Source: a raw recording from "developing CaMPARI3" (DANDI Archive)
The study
CaMPARI is a fluorescent calcium sensor that violet light converts permanently from green to red while calcium is high. It also dims reversibly when it binds calcium. To develop CaMPARI3, the authors expressed CaMPARI1 and candidate variants in mice with viral vectors and compared them by two-photon imaging of living visual cortex.

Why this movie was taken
It is one of many recordings made to compare variants. Mouse phpV15-4 (P60) expresses CaMPARI1 variant 15 from a retro-orbitally injected PHP.N-capsid virus. It was imaged at 950 nm, 90 µm deep by the recording's name, during visual stimulation of unrecorded type and timing; whether violet light was given in this excerpt is not stated. Left: fluorescence, darker when calcium rises. Right: the same area, dimming below each pixel's 85th percentile in noise units, whiter for more dimming. 150 frames, 0.4 s apart (12 raw frames averaged), 0–59.6 s; scale not recorded. This is a smoothed 172 × 172 px crop of a 512 × 512 field, placed to include the clearest local dip in the authors' traces, so not a random sample. Motion and bleaching are uncorrected; faint flickering mottle is noise, and movement, stray light or vessel shadows can also show.

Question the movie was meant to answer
Does this variant's fluorescence change in living visual cortex during visual stimulation, and if so where and when?

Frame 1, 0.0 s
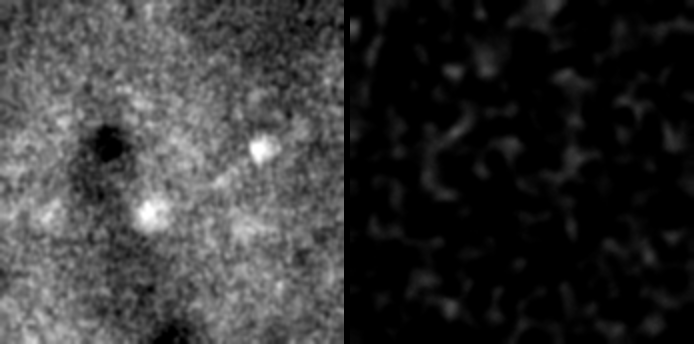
The tissue is superficial visual cortex in a living mouse, 90 µm down by the recording's name, which in mouse V1 is usually near the border of layers 1 and 2. Most of the volume there is neuropil, a felt of fine dendrites and axons with scattered cell bodies and blood vessels. The infected cells make CaMPARI1 variant 15, in which calmodulin and a calmodulin-binding peptide are fused to a photoconvertible fluorescent protein. When a neuron fires, voltage-gated channels admit calcium, calmodulin grips the peptide and the green state dims. Pumps and exchangers then clear the calcium and brightness returns. The recording asks whether visual drive lowers fluorescence this way, and in which structures.

At the start the tissue shows no clear calcium rise: the dimming map holds only weak mottle that outlines no cell. The neuropil glows diffusely, and two compact structures stand out, probably small somata or thick processes carrying much sensor. A faint streak leaving one of them may be a dendrite. Their brightness reflects expression as well as calcium, so it cannot by itself be read as inactivity. The two dark patches are probably vessels or their shadows, since blood carries no sensor; an unlabelled cell body is possible.

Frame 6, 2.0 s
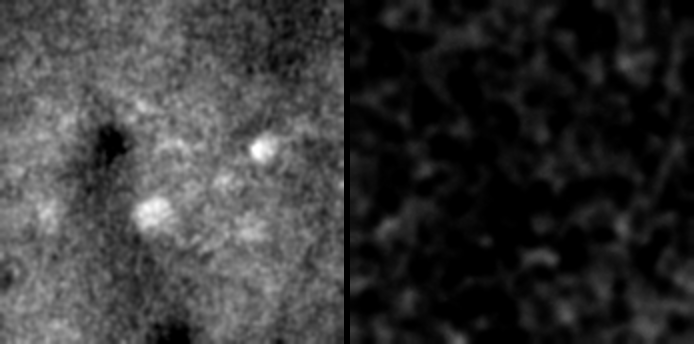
The superficial neuropil stays quiet until about 1.2 s, then begins to dim faintly and broadly by 2.0 s. The dimming spreads through much of the tissue, somewhat more on the side below the smaller bright structure, with no single cell body standing out. It builds over two successive frames, which hints at more than flicker, but it remains weak. If it is calcium, the likeliest source is many fine dendrites and axons becoming active together, each too small to resolve, as visual input or a change in arousal can cause.

Neither bright structure dims clearly more than the neuropil around it, so neither shows a separate calcium rise yet. The streak beside the smaller one breaks into spots and a faint ring, perhaps a cell with a sensor-poor nucleus, becomes clearer between them, but the opening frame is noisier than the rest, so these need not be real changes in the tissue. The streak stays a possible dendrite. Whether the neuropil dimming deepens and then recovers will help separate activity from lasting drift.

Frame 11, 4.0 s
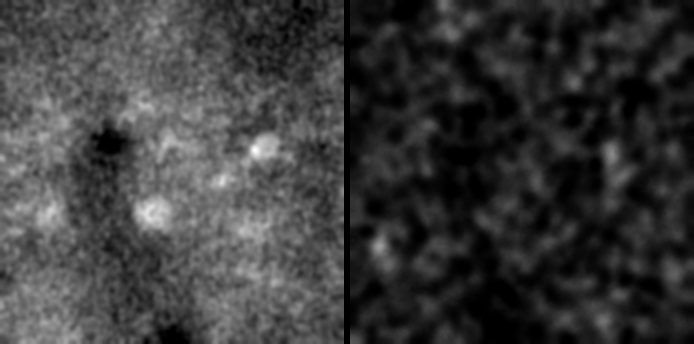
The smaller bright structure gives the first localized dimming, probably because calcium is beginning to rise in a small soma or thick process. From 3.2 s a weak patch appears at its lower edge, and by 3.6–4.0 s it stretches over the structure and just beyond, while the body turns from a compact bright shape into a dimmer disc with one bright spot. It has lost about 8% of its brightness by 4.0 s, against about 4% for the neuropil. The larger structure is down about 6%, so it may be starting to respond too. Tissue position is steady to within a fraction of a micron-scale detail, so sideways drift does not explain the change; a slight focus shift is harder to rule out and could account for dimming that starts off-centre.

The neuropil dimming spreads further by 2.4 s, then holds without clear deepening or recovery, which leaves sustained activity and slow drift both open. A second patch, beside the diffuse bright area near the far edge, persists throughout. A dark band joins the two dark patches, which favours a vessel or its shadow over an unlabelled cell.

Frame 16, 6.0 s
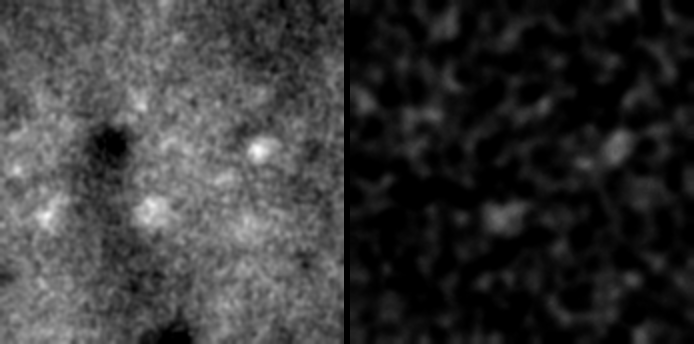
The smaller bright structure now dims and partly recovers, as expected if calcium enters during a brief burst of firing and is then cleared. Its dimming tightens onto the body at 4.4 s, is deepest at 4.8 s, about 12% below its bright state, and weakens until 6.0 s. The larger structure dims almost in step, by about 9% at 4.8–5.2 s across most of its profile, and is still about as dim at 6.0 s, so it is slower to recover rather than later to respond. An arc between them, near the earlier faint ring, dims only around 4.4–4.8 s. Several cells or processes may therefore have been active together, possibly through shared input, though the stimulus timing is unknown.

The neuropil dimming also lifts by 5.6–6.0 s, which weakens steady drift or bleaching as its cause. The tissue shifts sideways very little, and both structures dim well beyond the neuropil's 3–5%, so calcium is now the better reading, although a small focus shift that reverses cannot be excluded. The smaller structure's leftover dimming sits toward one side.

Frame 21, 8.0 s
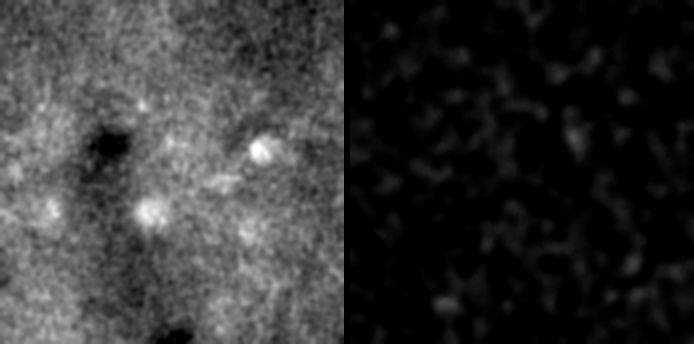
Both bright structures return to near their brightest level, as expected when firing stops and pumps and exchangers clear calcium, letting the sensor release it and brighten. The smaller structure's dimming fades through 6.4–6.8 s and is essentially gone by 7.6 s. The larger one recovers a little more slowly, still about 4% down at 7.6 s with only a faint partial rim of dimming, which could mean longer firing or slower clearance in a bigger compartment. The neuropil quiets too, and by 8.0 s little dimming remains, which further weakens bleaching as the cause.

The bright cell or process beyond the vessel hardly changes, so the recovery is not a uniform brightening of everything that carries sensor. The streak reconnects toward the smaller structure, keeping a dendrite plausible. One small elongated patch beside the smaller structure stays weakly dim from 7.2 to 8.0 s. It could be an active process, but it borders a dark strip, so slight movement could produce it.

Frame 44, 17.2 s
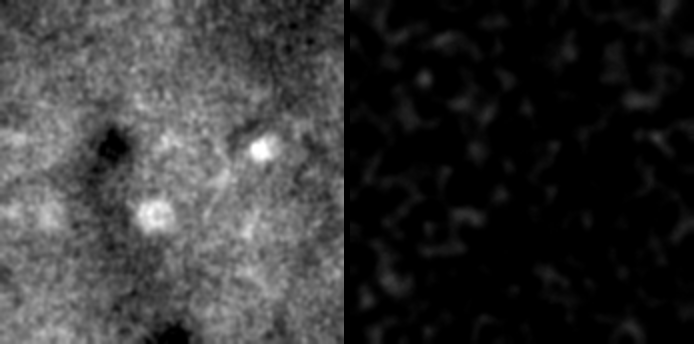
The cortex goes through a second, broader round of dimming, probably another bout of shared activity in which calcium enters many neurites and at least two larger structures before being cleared. The tissue is quiet at 9.6 s and begins to dim at 10.4 s. By 11.2 s the neuropil has lost about 5% almost everywhere, slightly more than before, and the smaller structure about 12%. A few small patches elsewhere dim more than the neuropil around them at the same moment and may be single active processes or cells. By 12.8 s the neuropil is recovering while both bright structures remain about 10% dim. At 14.0 s only a weak patch persists at the larger one, and 15.6–17.2 s is quiet.

The larger structure is deepest at about 12.4 s, nearly a second after the smaller one, as if it filled with calcium more gradually this time. Repeated stimulation or arousal could drive such shared rounds. Recurring brain movement fits less well, since the tissue keeps its position and the thin process between the two structures stays visible with about the same contrast. That process now reaches toward the larger structure, making its origin at the smaller one uncertain.

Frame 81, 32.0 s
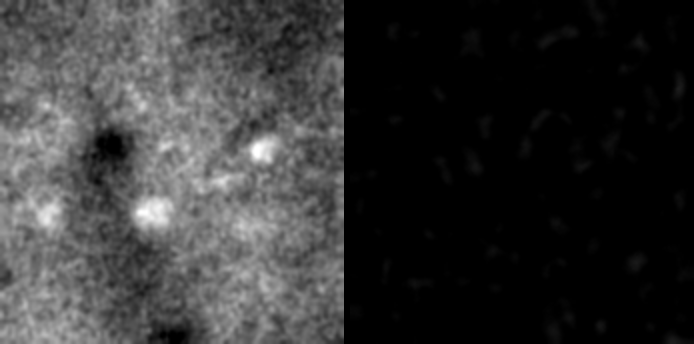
Two rounds of activity pass here, and a different structure leads each, probably because each round recruits a different mix of neurons. In the first the neuropil dims from about 18.4 s and is deepest near 19.6 s. The smaller structure loses about 12% by 20.0 s, but the larger gives its strongest response yet, fading about 14% by 20.8 s and staying clearly dim to 22.0 s, after the neuropil has nearly recovered. All is quiet by 24.0 s.

In the second round the smaller structure gives its strongest response yet, probably a burst of firing that admits calcium faster than pumps and the sensor's own calcium release can reverse it. It is bright at 26.0 s, has faded by about 18% almost to neuropil level by 27.2–27.6 s, stays about 15% dim through 30.0 s and is nearly restored by 31.6 s. The neuropil dims about 4% at 26.4–27.2 s and eases from 28.0 s, consistent with shared input. The larger structure dips about 9% only briefly, near 27 s, then stays about 5% dim to 30.0 s. The vessel keeps its outline and the tissue does not shift, so the swap between the two structures is hard to explain by shared movement, although local focus change remains possible. Full recovery by 32.0 s shows that the dimming was reversible rather than bleaching.

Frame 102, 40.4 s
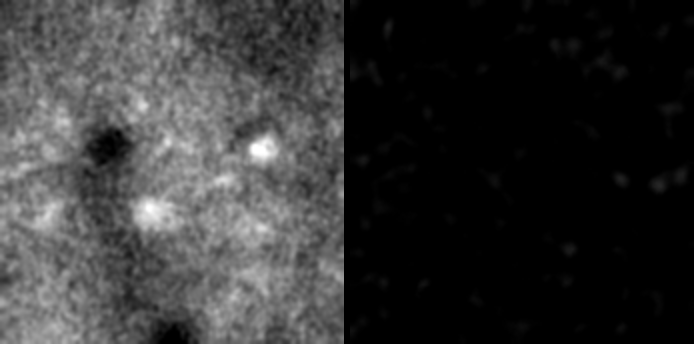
The cortex goes through another round of shared activity, probably a brief volley of input that admits calcium into many fine neurites and a longer calcium rise in the smaller structure. All is quiet at 33.6 s. From 34.0–34.4 s the neuropil dims, reaching about 3% at 34.8 s, and the smaller structure dims with it. The neuropil is already easing at 36.0 s, while the smaller structure stays 11–13% dim from 35.2 to 37.6 s and is bright again by 39.2–40.4 s. Prolonged firing or slower calcium clearance in a thicker compartment could explain the difference.

The larger structure responds more weakly, losing about 8% at 35.2 s and staying 5–6% below its bright state until 37.6 s. In the dimming map only patches along its edge stand out, but its centre and rim fade together, so weak activity explains this better than a shifting edge does.

The neuropil has now begun to dim near 2, 10.4, 18.4, 26.4 and 34 s, a steady 8 s rhythm. This makes repeated visual stimulation plausible, since spontaneous arousal is seldom so regular, but without stimulus times it remains a guess.

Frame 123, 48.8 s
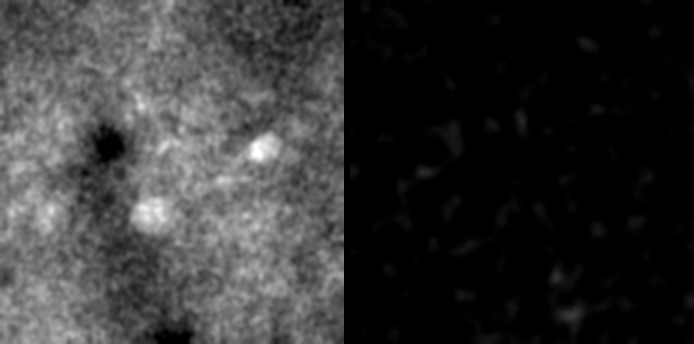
The larger bright structure now gives the clear response, probably a burst of firing that fills it with calcium, while the smaller one takes only a small part. The tissue is quiet at 41.6 s. The larger structure is already about 8% dim at 42.4 s, reaches 12% by 43.2 s and holds there to 44.4 s, most strongly toward one side. By 44.8 s the neuropil, which dimmed only about 3%, has mostly recovered, but the larger structure is still about 10% dim at 46.0 s and 7% at 47.2–48.0 s, and is nearly restored at 48.8 s. Slow calcium clearance, continued firing or slow sensor release could each explain this longer tail.

The smaller structure dims by only 4–6%, latest at about 44.4 s when the neuropil is almost back, so it responds weakly and after the larger one, the reverse of the previous two rounds. That argues against one shared focus shift and suggests the two prefer different inputs, perhaps different stimulus features, though this is a guess. It also argues against a fixed delay from one to the other. Onset near 42 s fits the 8 s rhythm.

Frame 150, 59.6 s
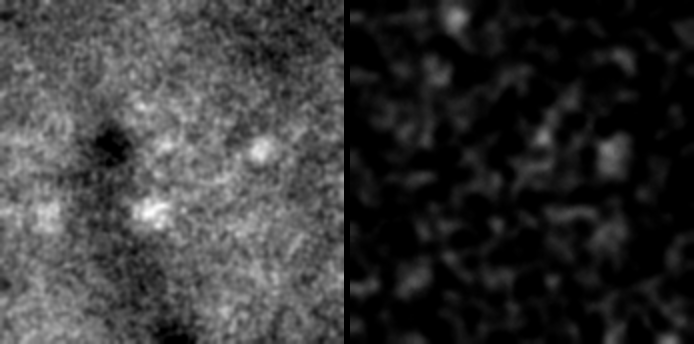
Two more rounds of activity occur, and the two bright structures take part in both, probably with a different balance of firing each time. From about 50 s the neuropil dims about 3%, and at 51.6 s both structures are about 12% below their bright state, as expected if calcium fills both. They stay 7–9% dim through 53.6 s, outlasting the neuropil, and the tissue is quiet from 55.6 to 57.6 s, when the larger structure is brighter than at any time before. At 58.4 s the neuropil dims broadly again. By 59.2 s the smaller structure has faded by about 10% from 57.2 s and the larger by about 9%. The larger still looks bright because it started from that unusually bright state. Its ragged look in the last frame is mostly noise. The movie ends before this dimming can recover.

Onsets near 50 and 58.4 s extend the 8 s rhythm, supporting repeated stimulation without proving it. Across rounds both structures usually dim, in proportions that change, so differing but overlapping input preferences fit better than strictly opposite ones. Overall, this variant probably reports repeated, reversible calcium rises: brief and widespread in neuropil, often longer in the two structures. Without stimulus times, visual tuning cannot be judged from single responses.

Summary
Neurons in this patch of superficial visual cortex make CaMPARI1 variant 15, which dims when firing admits calcium and brightens again as calcium is cleared. The neuropil and two bright structures, probably small somata or thick processes, dimmed in eight rounds separated by quiet periods. Neuropil dimming began near 2, 10.4, 18.4, 26.4, 34, 42.4, 50 and 58.4 s, so the period is 8 s.

Neuropil dimming was broad, 3–5% deep, and usually began to lift within about a second of its low point. The structures lost 6–18% and often stayed dim for 3–4 s. The smaller responded most strongly at 27–31 s (about 18%), the larger at 20–22 s (about 14%) and again at 42–47 s (12%), and both about equally at 51.6 s. Brightness returned after every completed round, so bleaching does not explain the dips. The last round was cut off. The tissue shifted sideways by less than half an original pixel, so lateral movement explains little; small focus changes cannot be excluded.

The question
Largely answered for whether and where, less so for cause. Fluorescence changes, repeatedly and reversibly, in this cortex. The strongest evidence is that the two structures trade places while the vessel keeps its outline: the larger fades most at 20.8 s, the smaller at 27.6 s, the larger again at 43–44 s. The frames at 17.2 and 40.4 s show the quiet state between rounds, and 59.6 s shows an unfinished round.

External timing now looks likely. A second recording from this mouse and recordings from three other mice, two with variant 15 and one with variant 13, also dim about every 8 s, always starting about 4 s and deepest about 5–6 s into each 8 s cycle counted from the start of the recording. A spontaneous rhythm would not keep that phase. In published CaMPARI work, gratings moved for 4 s and were followed by 4 or 8 s of gray (PMC9871923); the 4 s gap would give this cycle, though that this recording used it is an inference. A recording from a variant 9 mouse had almost no such field-wide rhythm. Stimulus times are still needed to prove that vision drove the dips, and a crop chosen for a clear dip cannot say how common responses are.

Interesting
1. The two structures responded in different proportions from round to round, perhaps because they prefer different but overlapping stimulus features. Fairly sure of the difference, unsure of the cause, since each round is a single trial and cortical cells vary from trial to trial (PMC5519560). Align the traces to stimulus identity over many repeats.

2. In several rounds (about 3–5, 19–20, 43 and 58 s), dimming began at one edge of the smaller structure, then shifted across it. Calcium might enter from an attached process first, but a small focus change would look similar. Low confidence. Image faster, in several planes, with a calcium-insensitive second label.

3. The whole neuropil dims every 8 s. Neuropil in mouse visual cortex responds strongly and reliably to gratings (PMC5519560), so shared synaptic input is likely. However, calcium-insensitive GFP also dims there when gratings appear, because of blood-flow changes (PMC12119086). The vessel seen here did not widen during the dips, the two structures dimmed far more than the neuropil, and the variant 9 field hardly dimmed, all of which favour calcium without excluding a vascular share. Sure of the rhythm, moderately sure it is partly calcium. Compare stimulus and blank periods with a calcium-blind mutant sensor while recording vessel diameter, pupil and running.

